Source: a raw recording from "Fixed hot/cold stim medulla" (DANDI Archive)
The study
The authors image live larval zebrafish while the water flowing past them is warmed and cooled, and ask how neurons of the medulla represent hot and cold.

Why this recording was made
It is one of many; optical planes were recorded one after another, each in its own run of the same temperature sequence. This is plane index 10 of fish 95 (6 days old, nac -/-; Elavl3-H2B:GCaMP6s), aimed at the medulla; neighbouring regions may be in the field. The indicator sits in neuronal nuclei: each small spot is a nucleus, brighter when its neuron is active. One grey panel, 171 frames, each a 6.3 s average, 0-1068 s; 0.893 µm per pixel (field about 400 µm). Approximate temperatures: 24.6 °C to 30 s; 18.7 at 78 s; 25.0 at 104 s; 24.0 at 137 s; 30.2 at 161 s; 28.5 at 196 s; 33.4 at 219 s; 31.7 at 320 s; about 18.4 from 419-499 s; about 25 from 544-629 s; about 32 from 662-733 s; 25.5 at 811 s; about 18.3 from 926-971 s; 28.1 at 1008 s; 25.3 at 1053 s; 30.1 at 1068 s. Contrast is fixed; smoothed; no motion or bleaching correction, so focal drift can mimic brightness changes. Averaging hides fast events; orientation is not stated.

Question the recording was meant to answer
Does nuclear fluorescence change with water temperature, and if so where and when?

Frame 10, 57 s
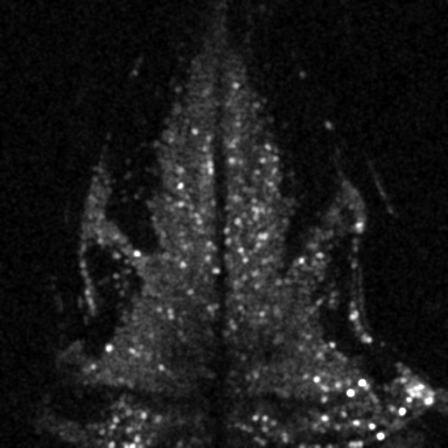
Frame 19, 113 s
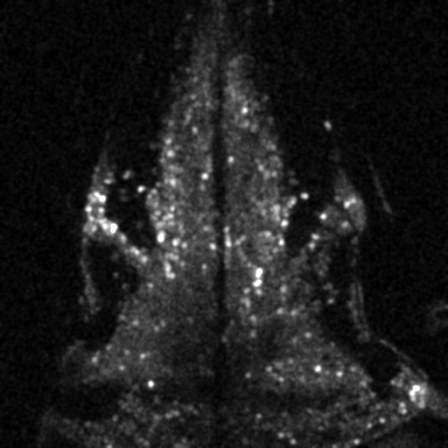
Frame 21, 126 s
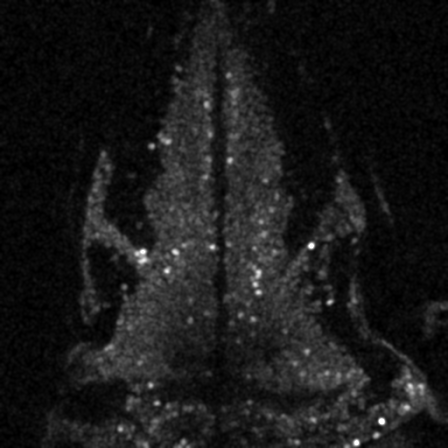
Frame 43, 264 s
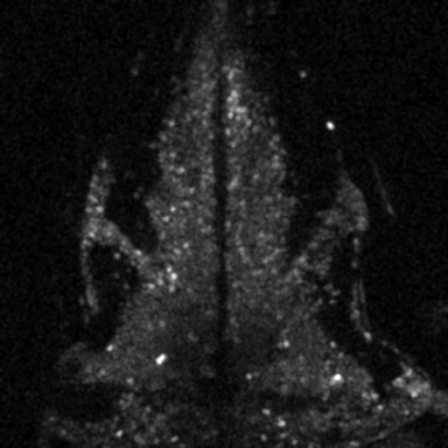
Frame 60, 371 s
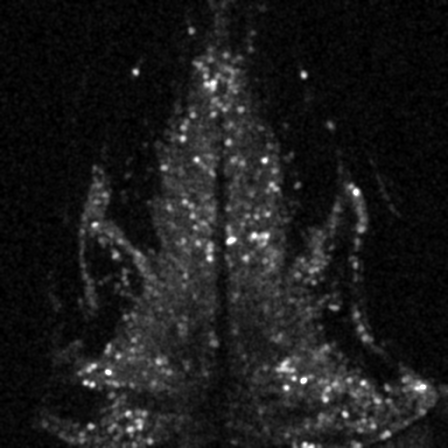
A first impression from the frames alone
One recurring neuron seems out of phase with the cold population, quiet at its crest and bright around it. Seen by eye: a nucleus at apparently one position is bright at 57 s, at 484-515 s, at 609-635 s, at 880 s and at 974-993 s. It is not conspicuous at the cold crests shown (396-427 and 936-942 s) or during the warm holds (239-333, 697-760 s). It is therefore on early in cooling, late in cold or near baseline, while many cold cells do the opposite. Inference: it may be inhibited by the main cold population, may prefer moderately cool water or the end of adaptation, or may follow a motor state. The notes mention only rows that outlast cooling, not a cell with a gap at the crest.

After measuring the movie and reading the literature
Blinking "anti-cold" cell mostly follows focal drift
A brain cell that seemed to switch off whenever the fish was coldest is a real, active cell, but at those moments the brain had also shifted away from the focus in which the cell is seen, so the gaps cannot be read as the cell going quiet.

The reader saw something real. One nucleus in the caudal medulla glows and fades at all the listed times, at a position constant to a pixel, and is dim at 3 of 3 cold crests. It is bright early in cooling in only 2 of 3 coolings; in the second it stays dark until well into the cold hold.

The proposed meaning, a cell silenced when the cold population peaks, is not supported, because the tissue moves through focus as the water changes temperature. The midline cleft closes and opens at the caudal tip, and dim background texture runs along one curve that follows it (rho 0.93). That curve is depth: the cold end of this movie matches plane 12 of the same fish at its warm end (r 0.84), the reverse pairing only 0.20; planes 14 and 5 agree in direction, weakly. Position on the curve depends on recent thermal change, so 25 °C can mean very different focus.

Of 22 dim crest frames tested, 20 lie outside the range of focus in which this cell was ever clearly bright. A single focus curve reproduces the three crest values, the silence at 546-584 s and the bout at 25 °C, although this fit is in-sample. Two of two neighbours examined light at later positions on the same curve.

Several measurements go against focus as the whole story. At equal focus, the cell is about three times dimmer at 960-979 s in the cold hold than at 879-891 s in early cooling, yet it is bright in the earlier 18.3 °C hold. Ten other in-focus frames are dim. Held-out prediction from focus is weak for the two epochs containing crests 1 and 3 (R2 0.29, 0.27), and the strongest value, 0.65, needs a third texture component that may carry activity. The local texture at crest 3 looks in focus. And in warm water, in focus, 25 of 27 frames are dim, with two isolated flashes: the cell is genuinely quieter in heat.

So what is seen is that focus and brightness leave together at the crests; that focus causes the gap is inferred, at about 70%. True weakening in strong cold remains possible and could coexist. No z-stack, second colour or tail record is available to decide, and the cause of the tissue movement is untested.

The claim covers this one cell. Of five further gap cells in the movie, drift explains two moderately, one weakly and two not at all by the same measure. The record names no such cell and the source paper was not found. The nearest opened work (PMC10310322) reports temperature-coding neurons but, in the passages read, no such gap. The practical message is to check gaps at thermal transients against a focus index first.

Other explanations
True dimming at strong cold, including inhibition by the cold population: about 15%. For: 3 of 3 crests dim; correlation with cold activity below 24.7 °C is -0.23; points a and e above. Against: 20 of 22 crest-gap frames are outside its plane; cold activity alone has held-out R2 below 0; also dark in frames 88-94 when cold activity is low. No test of inhibition is possible here.
Preference for mildly cool or adapted temperature: about 10%. For: the bright bouts are near-neutral drive, and s resembles high-passed temperature (|r| 0.84, tau 60 s), so the two are partly collinear. Against: dark at frames 137-138 (24.6 °C, in plane). Not fitted as a model.
Texture measures brain state rather than focus: under 5%; midline anatomy and cross-plane matching argue against.
Different nuclei in one position: under 5%; constant to 1 px.
Motor state: cannot tell; no tail data in the file.

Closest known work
Nearest opened: PMC10310322 (MINE, zebrafish thermoregulation; passages read). Same: H2B:GCaMP6s, temperature stimuli, planes imaged one by one; neurons encode absolute temperature, its derivative or acceleration. Differs: 22-30 °C, no cold crest, 5 µm spacing; no crest-gap cell and nothing on focal drift in the passages seen.
PMC7318612 (z-motion artefacts in two-photon imaging; abstract only, the opened text gave no match to my words). Same kind of artefact; differs in being movement-driven, in mouse.
PMC9831669 (mouse spinal inhibitory neurons and cold sensitivity; abstract only): bears only on the inhibition rival.
Left as new: nothing biological; a worked example of thermally timed drift resembling tuning in one cell.

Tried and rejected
Saturation: about 0.05% of pixels. Bleaching: highest value comes late, 885-891 s. Lateral drift: tracked and removed. Averaging and smoothing: 6.3 s averaging and 1.3 px smoothing cannot make gaps of 40 s or more, though they could merge a burst into the single-frame flashes; the excerpt covers nearly the whole run. The single plane without axial correction can produce the gaps. First registration script failed, redone. Local template: ambiguous at the crests. Other gap cells in the main movie: 5 of 6 besides this one counted (6 total, null mean 0.3); plane R2 is 0.34 and 0.33 in two, 0.19 in one, and -0.03 and -0.02 in two, so drift does not account for 2 of the 5 by this measure. Across 576 ROIs s predicts better than temperature in 65%, but weakly (median R2 0.06 against -0.05). Trace correlations in other movies were not used as replication, since the stimulus and the drift are shared.

